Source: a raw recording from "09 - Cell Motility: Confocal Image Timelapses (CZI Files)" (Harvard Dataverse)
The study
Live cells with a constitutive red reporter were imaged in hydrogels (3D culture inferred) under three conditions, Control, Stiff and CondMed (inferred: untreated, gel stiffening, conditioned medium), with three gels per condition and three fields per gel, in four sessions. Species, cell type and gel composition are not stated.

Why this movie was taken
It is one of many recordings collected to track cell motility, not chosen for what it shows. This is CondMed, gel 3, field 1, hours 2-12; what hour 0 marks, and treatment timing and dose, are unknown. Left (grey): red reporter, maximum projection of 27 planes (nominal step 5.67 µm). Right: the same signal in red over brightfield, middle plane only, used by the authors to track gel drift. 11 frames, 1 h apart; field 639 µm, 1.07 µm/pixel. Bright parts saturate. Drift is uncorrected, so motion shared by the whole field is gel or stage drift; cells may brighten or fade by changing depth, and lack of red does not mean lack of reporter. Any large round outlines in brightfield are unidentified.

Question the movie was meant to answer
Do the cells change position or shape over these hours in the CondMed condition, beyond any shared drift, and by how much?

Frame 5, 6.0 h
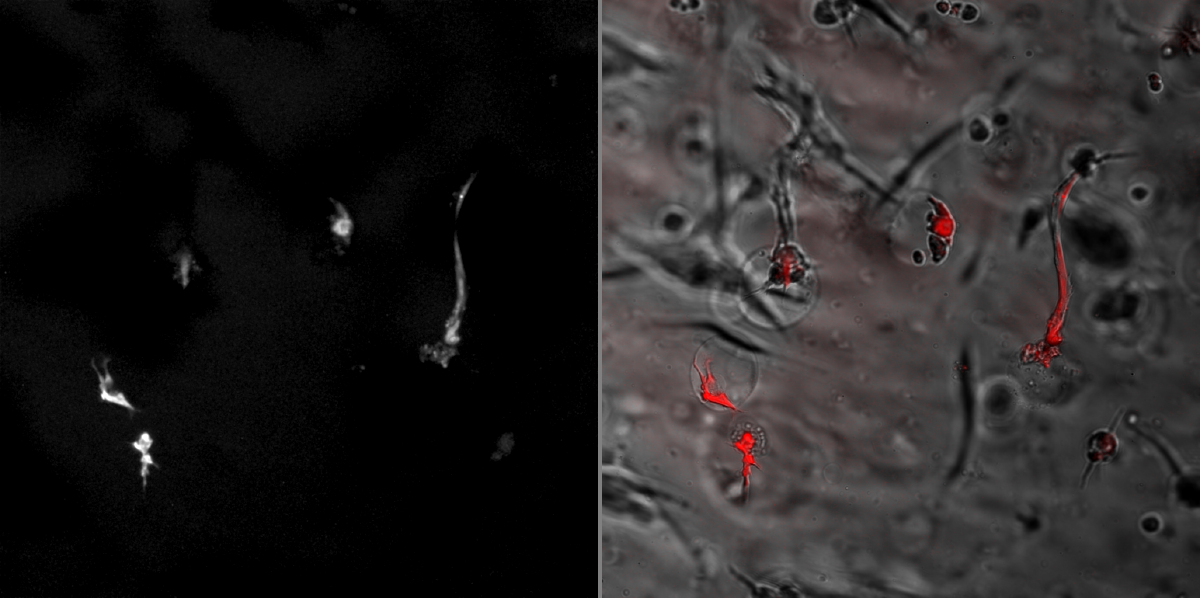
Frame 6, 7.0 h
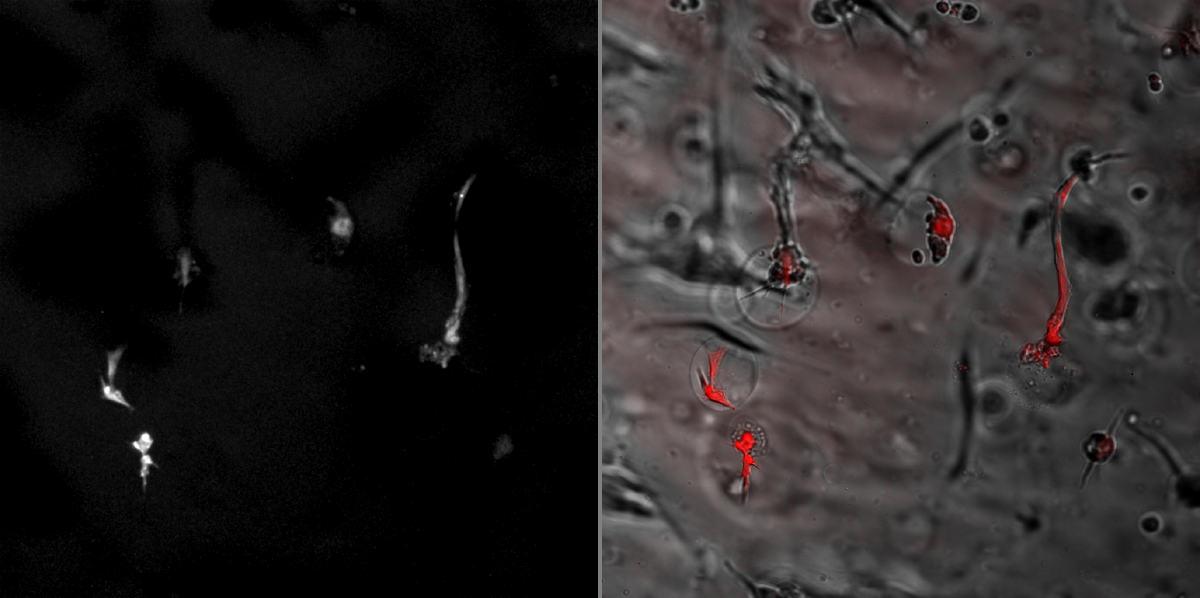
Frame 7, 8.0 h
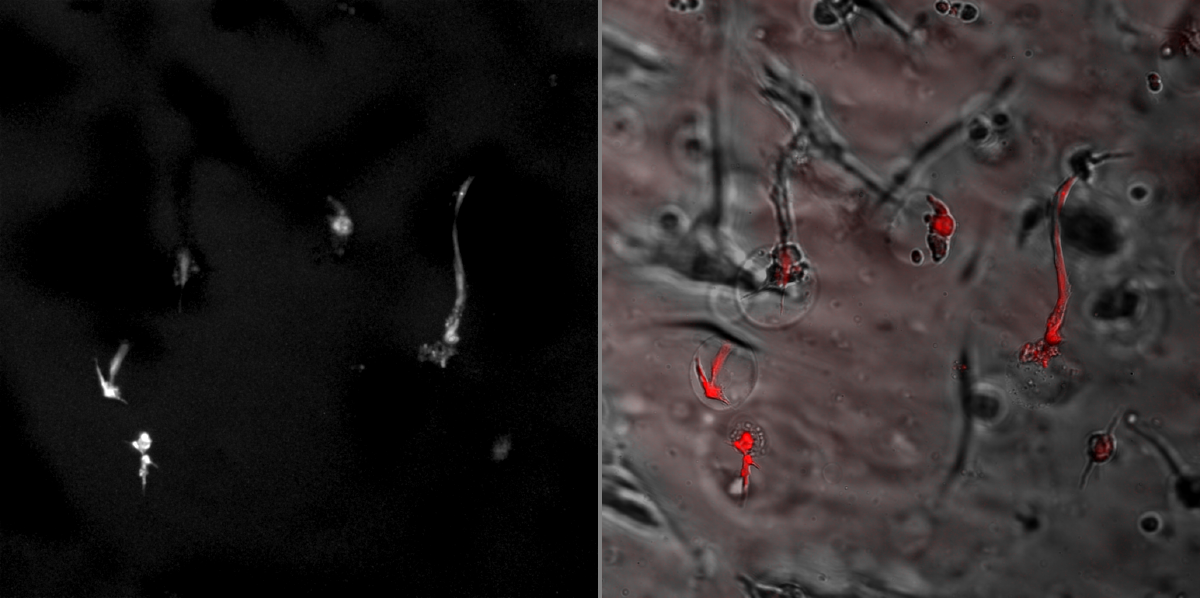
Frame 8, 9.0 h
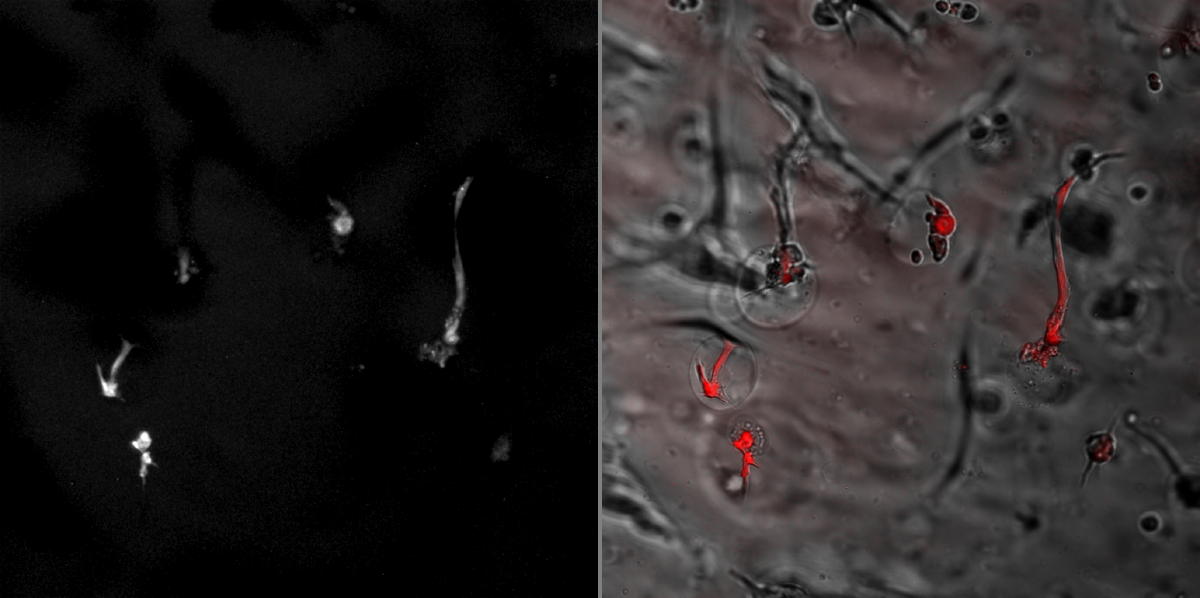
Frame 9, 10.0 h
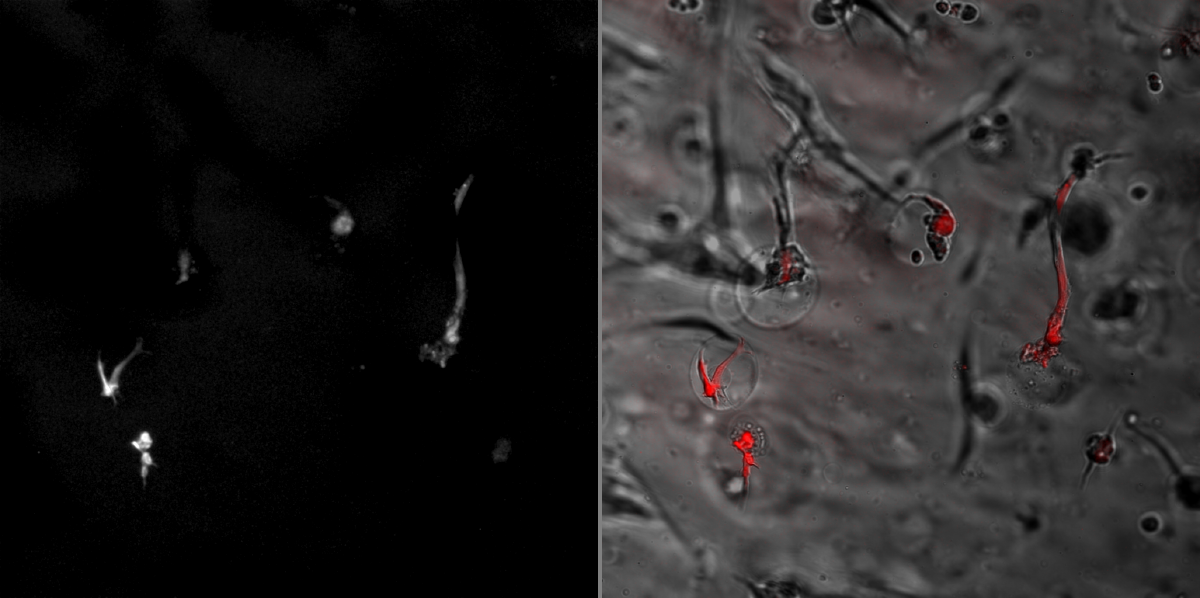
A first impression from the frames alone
A long-lived V of two competing prongs alternates dominance while the rear lets go, turning the cell without clear migration. Seen: one tail becomes two prongs (frame 5). Reach, thickness and reporter content then shift between inner and outer prong for about six hours. The old pointed lower end withdraws from the rim (frame 7), and the thicker outer prong ends as the main reporter-filled front. The prongs often change in opposite directions, one filling while the other thins or drains. Established: protrusions in one cell can compete for cytoplasm, membrane tension and actin regulators. Inference: the curved rim may offer two similar footholds, so neither front wins quickly. Both prongs also extend together at frame 9, so the opposition is not strict.

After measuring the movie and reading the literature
Forked cell shifts its contents between two arms
In one gel cell, over six hours, a second arm appeared, filled with the red marker and then thinned while the first arm filled, as the cell turned about one fixed corner; whether the two arms actually compete was not shown.

The test that competition needs came out inconclusive. Hourly changes in the two arms' shares of reporter are anticorrelated (r=-0.87, six steps), but three independently varying compartments give as strong a value in 16 % of simulations. In amounts, p is 0.035-0.114 across nine settings. Arm lengths do not oppose (r=+0.22). So a handover is seen, and competition is untested.

What is seen concerns one cell of 20 segmented objects in six movies. It lies at a round outline of unknown nature and starts with a single upward tail and a pointed lower-right end. At 6 h a second, inner arm appears, and the V lasts to 12 h. The lower-right end empties between frames 5 and 7, from 42 to 2 % of signal. The inner arm holds about 30-34 % at frames 6-8 and then falls to 11 %. The outer arm rises from 2 % at frame 6 to 55 % at frame 11. The rise and fall are also present in raw units.

Four details of the first reading change. Content dominance passes once; it does not alternate. At frame 7 both arms gain while the rear empties. A thin strand still reaches the lower-right rim in brightfield, so the rear is not fully released. The signal centroid moves about 19 um after drift correction, pivoting round a fixed lower-left corner.

Could the data handling produce this? Drift, repeated frames and dimming cannot. The maximum projection could distort amounts: it does not measure volume, and bright parts saturate. Movement in depth is unlikely to drain an arm within a 27-plane projection, but only the stack can settle it. Brightfield darkness under the red is not independent evidence, since the overlay may darken it.

No opened movie repeats the pattern (0 of 5). One cell in another conditioned-medium gel grows a new arm as an old one thins, and a neighbour in this field changes shape nearly as much (overlap 0.15 against 0.11). No effect of condition or of the rim can be drawn from one cell.

The nearest opened paper reports fibroblasts in collagen extending and retracting protrusions on the spot (PMC2764386). Split protrusions with one retracting are known in degradable PEG gels (PMC3857815), and opposed arms on patterned networks and in forked channels (PMC12757058; PMC10150694). The record does not mention this event. I judge it ordinary repolarisation, real and well seen; what is left as new is one descriptive example.

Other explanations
1. Arms vary independently and cross once. For: compositional null P=0.16, amount p mostly 0.05-0.11, lengths uncorrelated. Against: near mirror image in frames 7-11, a post hoc window. This is a reading within ordinary turnover and is at least as likely as active competition.
2. Tilt or movement in depth. For: no z-stack. Against: the red panel projects 27 planes (nominally about 150 um), so tilt within the stack should foreshorten rather than drain. About 6 %; not excluded.
3. Two overlapping cells. For: the arms differ in texture. Against: shared body throughout. About 4 %.
4. Bleaching, dimming or saturation alone. Against: one arm rises in raw units while the other falls. About 2 %.
5. A curved rim offering equal footholds, as a contributing cause. Both tips come near the projected rim by eye; the outline is unidentified and no other movie gives a matched case. Cannot tell, about 10 %.

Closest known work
Nearest, PMC2764386 (opened, passages): fibroblasts in 3D collagen extend and retract protrusions 'on the spot' without net locomotion, over hours. Same broad behaviour; different gel, and no tracking of content between two prongs in the passages read.
PMC3857815 (opened, passages): HT-1080 cells in degradable PEG gel form split or secondary protrusions that shift round the body and retract at the rear. Same forked shape and loss of one arm; different cell, translocating.
PMC12757058 (opened, passages): seesaw oscillations between competing arms of cells on hexagonal micropatterns, citing Ron et al. 2024 (not opened) for one Y junction. Same idea of opposed arms; repeated oscillations, imposed junctions, actin measured.
PMC10150694 (opened, passages): HL60 cells in forked channels split into two fronts, both advance, then one retracts. Different cell, confined channels.
PMC6863396 (abstract only): membrane tension and rear retraction. PMC6162274 (abstract only): curvature guides cell position.
Left as new: only the description of one exchange of reporter between two arms at an unidentified outline.

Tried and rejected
Repeated alternation: rejected, one handover. Length competition: not found. A permutation p of 0.006 on rounded fractions: set aside, because it ignores that fractions share one total; the compositional null gives 0.16. Brightfield as independent proof of thickness: withdrawn, because the overlay's green and blue values fall from 61 to 19 as red rises at frame 5, so darkness under red may be the overlay. Rim-circle fit: unstable between frames, discarded. Needed but cannot be run here: prong volumes in the z-stack, intervals of minutes, actin or myosin reporters, matched forked cells away from outlines.

